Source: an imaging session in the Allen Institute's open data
# Inhibition in visual cortex changes hands during a first hour with new images

When a trained mouse began its task with a new set of pictures, average inhibitory activity in its primary visual cortex hardly moved. Underneath that average, inhibition changed hands. One set of interneurons surged, another fell away, and the two took several minutes to meet again. Over the next half hour, the whole population became more active during pauses between pictures, and the cells that fill those pauses doubled their response. The signal that a picture had changed stayed steady throughout, and it was just as large when the mouse failed to report the change.

These observations come from one session in one mouse. Results from other work are cited, and mechanisms are proposals.

## The circuit and the experiment

Cortical inhibition comes from several families of GABA-releasing neurons. Parvalbumin (PV) cells inhibit the cell bodies of excitatory neurons, and somatostatin (SST) cells inhibit their dendrites. VIP cells mainly inhibit SST cells, which in turn inhibit them. In layer 1, neurogliaform cells and their relatives supply prolonged inhibition to the tips of dendrites (Neuron 2018, PMC6226614). Each family is usually studied in a separate animal. Here the calcium indicator jGCaMP8s was targeted to all inhibitory neurons, so different kinds could be watched together, though none could be identified by molecular type.

The recording followed 829 cell bodies in eight planes, nominally 37 to 374 µm deep, about 9.5 times a second. Activity is given as percentage change in fluorescence (% ΔF/F).

An adult male mouse, head-fixed on a running disc, watched one of eight natural images flash for 250 ms every 750 ms, and earned water by licking when the image changed. About 4% of flashes were omitted. Five minutes of grey screen came before and after the hour-long task, and ten repeats of a 30-second film ended the session. By the protocol, this was the mouse's first day with these images.

The mouse caught 157 of 246 changes (64%) and licked at 13% of comparable repeats. It ran for 81% of the task, at an overall median of 32 cm/s. Flashes excited 93% of cells, or 63% after the strictest removal of the glow from surrounding fibres (the neuropil).

Three groups recur below: onset cells, gap cells and running cells. They are extremes of a continuum, they overlap in part, and about half of all cells belong to none.

## 1. Two sets of interneurons trade places when the images begin

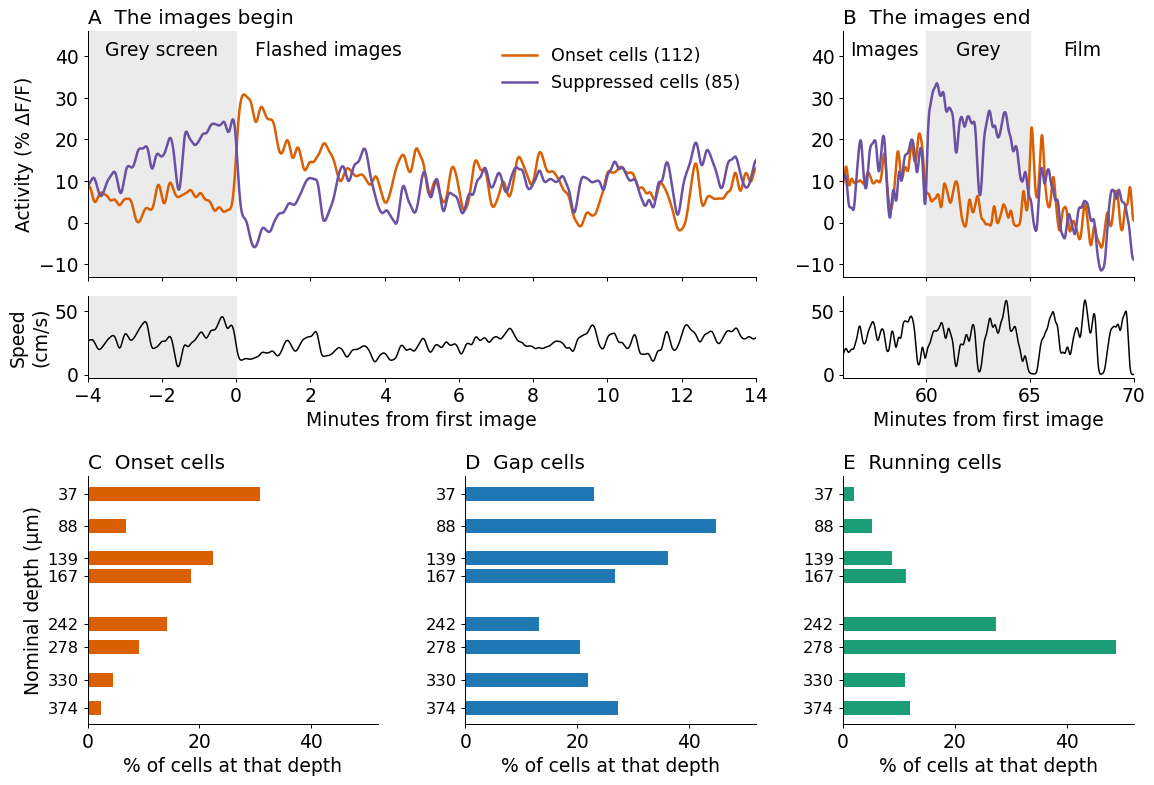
In the first minute of images, 112 cells (14%) rose by more than 10% ΔF/F from their level on the grey screen, and 85 cells (10%) fell by as much (panel A). The population mean moved by only 1.3% ΔF/F. In a typical later minute about 15 cells moved that far in each direction, and no later minute tested had more than 28 moving both ways.

The risers, the onset cells, went from 6% to 27% ΔF/F during running, then relaxed with a time constant of about two minutes. The suppressed cells dropped from 19% to about zero and recovered partway, with a time constant of about three. In that first minute the mouse also halved its speed and received five free rewards. However, the exchange began before the first reward, and at matched speeds of 20 to 30 cm/s the two sets still rose by 19% and fell by 16% ΔF/F. Onset cells favoured the upper planes, though unevenly, making up 31% of the top plane, 7% of the next and 4% of the two deepest (panel C).

Novelty is the obvious explanation, but this session cannot isolate it. Once elapsed time was allowed for, an image's first appearance added no reliable extra activity, a weak test because six of the eight appeared within the first minute. The onset cells also surged when the film began, from about 4% to 14% ΔF/F, although the protocol makes that film familiar (panel B). That is about half their opening surge. Across all cells, the steps at the start of the images and of the film correlated at 0.49.

At least part of the surge therefore looks like a response to patterned input after minutes of blank screen. Slow adaptation of excitatory drive could explain its decline, and inhibition from the onset cells could explain the mirror image in the suppressed cells. Fading novelty or arousal could also contribute. Any rivalry is not dominant from moment to moment: later in the task the two sets fluctuated together (correlation 0.46 after allowing for speed and image).

## 2. The response to a missing image doubles within half an hour

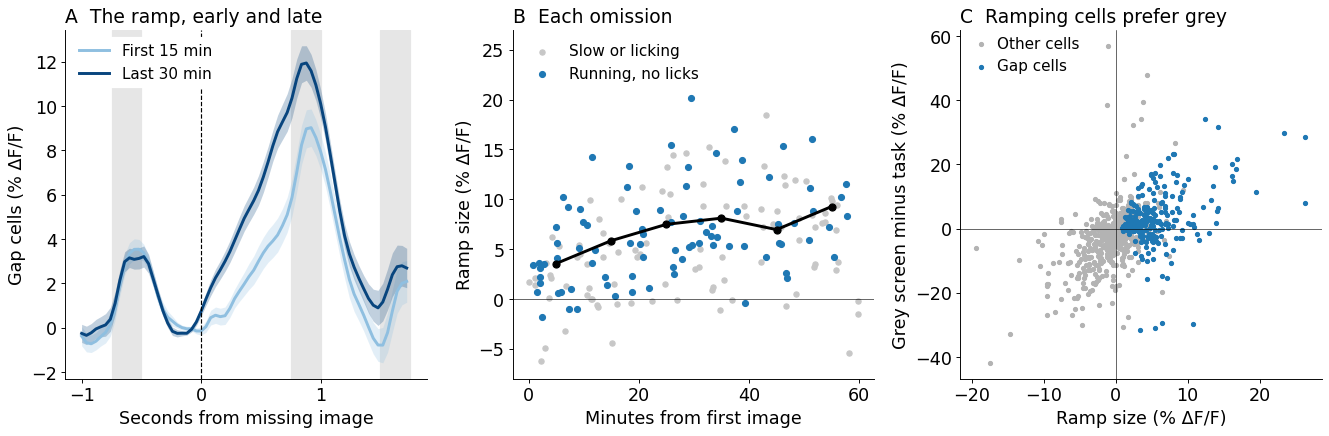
When a flash was omitted, 225 cells (27%) climbed through the pause. These gap cells made up 33% of the upper four planes and 21% of the lower four, with a peak of 45% at 88 µm. Randomly chosen flashes produced no such cells. Of cells picked on half of the omissions, 99% also rose on the other half.

Their ramp grew with time (panels A and B; grey bars mark flashes). On omissions when the mouse was running and not licking, it averaged 4.0% ΔF/F in the first 15 minutes and 8.1% in the last 30. Most of the growth was complete by about 25 minutes, and 82% of gap cells showed an upward trend.

The mouse ran faster later on, but at matched speeds of 31 and 32 cm/s the ramp still grew, from 4.3% to 9.7% ΔF/F. It grew in shallow and deep planes and survived strict neuropil removal. Nor had the cells simply become more responsive: their rise during an ordinary flash was 3.6% ΔF/F early and 3.5% late.

The change was not confined to gap cells. The remaining cells sank by 3.4% ΔF/F during early omissions and by only 0.4% during late ones. Onset cells shifted even more than gap cells, from a fall of 7% to one of 1%. The doubling is thus one face of a shared shift, in which the whole inhibitory network sustained more activity through a pause. Among the suppressed cells of the first minute, a group chosen without reference to omissions, growth went the same way but was uncertain (p = 0.07).

In this task, identified VIP cells are known to ramp during omissions of familiar images, whereas novel images drive them directly and leave little omission activity (eLife 2020, PMC7043888). That comparison was between sessions. If the gap cells include VIP cells, as their behaviour and shallow bias suggest, part of the shift towards the familiar pattern may take only tens of minutes. Electrical recordings from mixed cell types, however, found steeper ramps with novel images (Science Advances 2025, PMC12094227). The growth is far slower than the decay of the opening surge, so it probably reflects a second process. Without a familiar-image hour for comparison, learning cannot be separated from time spent on the task.

## 3. The ramp looks like a return to the grey-screen state

A ramp during an omission could announce a violated prediction. These cells suggest something simpler. Late in the session they turned upward shortly before the missing image was due, then climbed at a steady rate with no jump at the expected moment. By then they rose nearly as far in the first 300 ms of an omission as of a flash (3.0% against 3.5% ΔF/F), so the main effect of a flash was to cut the climb short.

Most of the same cells preferred a blank screen when no image was due at all. After the task ended, gap cells rose from 11% to 19% ΔF/F in the first minute of grey, at similar running speeds. The cells suppressed an hour earlier rose from 17% to 31% and averaged 25% over the whole five minutes. Onset cells went the other way, from 12% to 3% over those five minutes.

Across all cells, ramp size predicted the preference for grey over the task (rank correlation 0.53; panel C above). It also went with suppression at the start of the images (−0.43). Gap cells accounted for 60% of the suppressed cells but only 9% of the onset cells.

One property may thus show itself over a second and over minutes. A likely account is that each flash recruits a lasting inhibition, from which gap cells escape if the next flash fails to arrive. Its source is unknown: ramps were slightly smaller when onset cells had just been more active, but other cells predicted this equally well. Electrical recordings in this task likewise found that visual cortical firing ramps through omissions without a break at the expected time (Science Advances 2025, PMC12094227).

The identity of the onset cells is a guess. Mutual inhibition with VIP cells would suggest SST cells, but in layer 4 these respond more to familiar gratings than to novel ones (Journal of Neuroscience 2021, PMC8287992). In somatosensory cortex they also largely avoid layer 1 (Frontiers in Neuroanatomy 2019, PMC6503091), the nominal level at which onset cells were commonest. Layer 1 interneurons and novelty-driven VIP cells are other candidates.

## 4. Fast, deeper cells follow the legs

Activity rose with running speed in 661 cells and fell in only 22, counting correlations beyond 0.1 in either direction. The 137 most tightly coupled, with correlations above 0.4, are the running cells. They made up 49% of the plane at 278 µm and 27% at 242 µm, against 7% of the upper four planes (first figure, panel E). The planes at 139 and 167 µm had equally clean signals, so noise does not explain the contrast. The two deepest planes were noisy, and the apparent decline there may not be real.

Running cells also followed the screen more quickly than onset cells. Their flash response reached half height at about 55 ms, against 78 ms. After the image vanished, their signal halved in about 95 ms, against 220 ms. The order held within each of the four middle planes, although the faster rise was clear only during running, and gap cells and the neuropil rose as quickly. Only two running cells were also onset cells, whereas 57 were also gap cells.

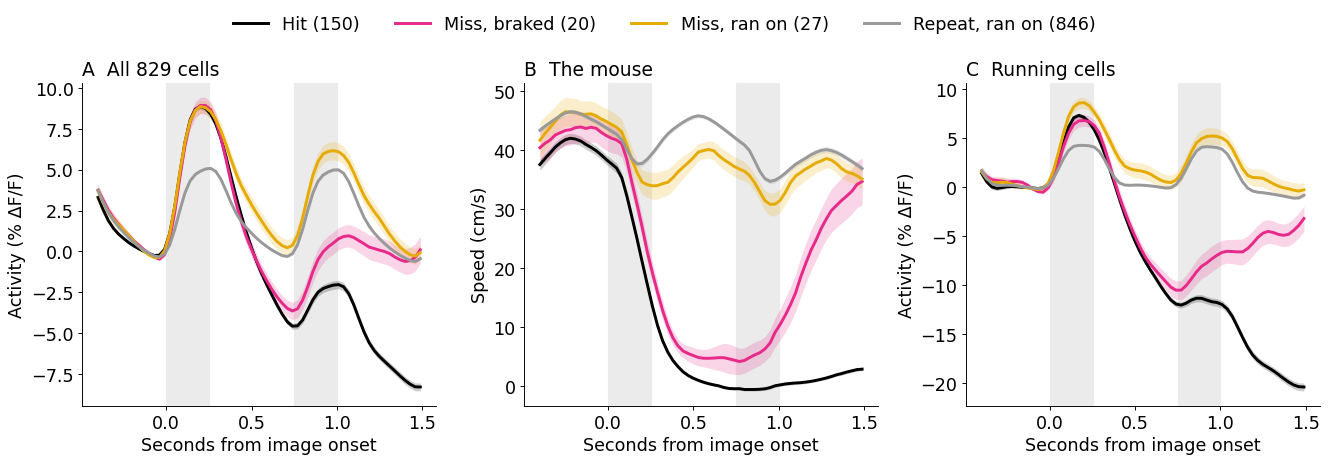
The mouse stopped to lick, and inhibitory activity dropped when it did. Between 1.5 and 3 seconds after a rewarded change, 83% of cells were reliably below their earlier level and 5% were above it. Running cells had lost 19% ΔF/F and onset cells only 3%.

The early part of this drop needed neither water nor licking (panel C; the figure shows trials that began during running). About 0.65 seconds after a change, running cells had fallen by 10% ΔF/F on hits. They had fallen by 9% on misses where the mouse braked without licking, and not at all on misses where it ran on. They also tracked speed on the grey screen. Brain movement is an unlikely cause, because the effect had nearly the same sign everywhere, trailed speed by 0.2 to 0.3 seconds and differed between groups sharing the same planes.

Locomotion is known to activate PV, SST and VIP cells during visual stimulation (eLife 2016, PMC5030095). The speed and depth of the running cells would fit PV cells near layer 4, where that family is dense in mouse somatosensory cortex (Frontiers in Neuroanatomy 2019, PMC6503091). Such cells would scale inhibition to the excitation arriving from the thalamus and from their neighbours. In a mouse that runs this much, what looks like suppression by reward is at first tied to stopping.

## 5. The change signal is intact when the mouse misses

A changed image raised population activity by 8.6% ΔF/F, against 4.9% for the preceding repeat. The response was reliably larger in 444 cells (54%) and smaller in seven. Unlike the ramp, it changed little over the hour, from 8.2% ΔF/F in the first quarter to 9.0% in the last. Its probable source is a fresh set of excitatory inputs that repetition has not yet weakened.

The size of this rise over the first 300 ms said nothing about whether the mouse would lick (panel A above). It measured 8.6% ΔF/F on hits and 8.5% on misses, with an uncertainty of about 0.5 on the difference. It was 8.7% even on the 27 misses where the mouse neither licked nor braked, so braking does not create it. Hit rates ranged from 39% to 84% across the eight images, with no relation to the size of the response.

A readout of the population, tested on flashes it had not seen, flagged 81% of hits and 84% of misses as changes. It flagged only 4% of correctly ignored repeats. The same response patterns separated hits from misses at chance: 0.50 on a scale where 1 is perfect. Activity before the change did slightly better (0.60), about as well as running speed alone (0.58). The cells' absolute levels just after the change reached 0.71, but the images, elapsed time and speed together gave 0.65 without any neural signal.

The mouse's own movements suggest that many misses were noticed. Of 89 misses, 22 drew a lick less than 0.2 seconds too late for a reward. On 47 others the mouse was running and never licked, yet it halved its speed on 43% of them, against 6% of comparable repeats (panel B).

These failures probably arise after the sensory signal has reached this circuit, in the decision to lick or in its timing. Excitatory neurons were not recorded, and a weak choice signal could hide in 246 trials. False alarms were in fact distinguishable from ignored repeats (0.75), though braking may account for that.

## 6. A pause fools the mouse more than its interneurons

The flash after an omission was always the same image as before, so licking at it never paid. The mouse nevertheless licked at 38 of 74 such flashes (51%), four times its usual false-alarm rate and close to its hit rate. It licked during only two of 56 comparable omissions. The returning image was the trigger.

The interneurons treated that image mostly as a repeat. Measured from the last tenth of a second before the flash, their response was 5.8% ΔF/F, against 5.2% for an ordinary repeat and 9.0% for a true change. On that measure the change readout flagged only 20% of these flashes. Even the small excess vanished after allowing for activity already climbing at the end of a pause.

Recovery from adaptation during the longer pause could make an old image resemble a new one, but it left little mark here. Nor did this circuit predict the individual errors. The change signal was about the same with and without a lick, and so was the preceding ramp (6.2% and 6.5% ΔF/F). As with misses, the deciding variation seems to lie elsewhere.

## 7. Broadly tuned cells together identify the image

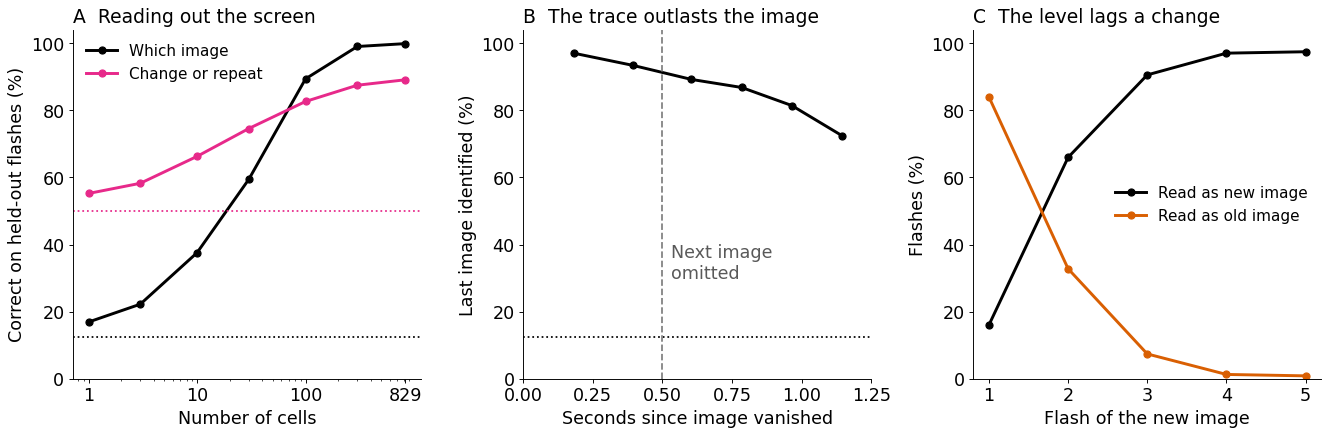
Single interneurons were poor guides to which picture was showing. Half responded to at least seven of the eight images, and only about a fifth had a flash-evoked rise that differed reliably between images. Yet their standing level of activity, averaged over the flash cycle, depended on the image in 92% of cells.

Together they were almost faultless (panel A). On repeated flashes, where chance is 12.5%, ten random cells identified the image 38% of the time. Thirty cells reached 59%, 100 reached 89% and 300 reached 99%. Thirty onset cells reached 79%, against 62% for running cells and 52% for gap cells. Running speed alone gave 17%. Telling a change from a repeat, where chance is 50%, reached 75% with 30 cells and 89% with all of them.

The calcium pattern outlasted the picture. At the end of an omission, more than a second after the screen went blank, it still identified the last image on 72% of occasions (panel B). On the first flash after a change, the standing pattern matched the old image 84% of the time, and it took three flashes to reach 91% for the new one (panel C). The rise evoked by that first flash already identified the new image on 84% of changes.

Each interneuron probably inherits a small image bias from the excitatory cells it pools, and slowly cleared calcium adds up that bias over flashes. Firing itself seems to switch at once. Estimated from the calcium signal, it matched the new image on 96% of first flashes and the old one on 2%, and it identified the last image at the end of only about half of omissions. Electrically recorded spikes in this task did not identify the image during omissions (Science Advances 2025, PMC12094227). The lingering trace is therefore not evidence of working memory.

## What remains open

Pupil size and eye position were not available, leaving running and licking as the only measures of arousal. State probably mattered: around minute 32, 138 cells stepped up together and only two stepped down. Cells in the four deeper planes also brightened towards mid-session, by 3% to 17% depending on the plane, which may be optical drift. The short-term comparisons above are less exposed to such shifts than the slow trends are.

The session leaves two testable predictions. If the ramp's growth reflects familiarity, it should start larger the next day with the same images. If the opening exchange reflects only the arrival of patterned input, it should recur at full strength.

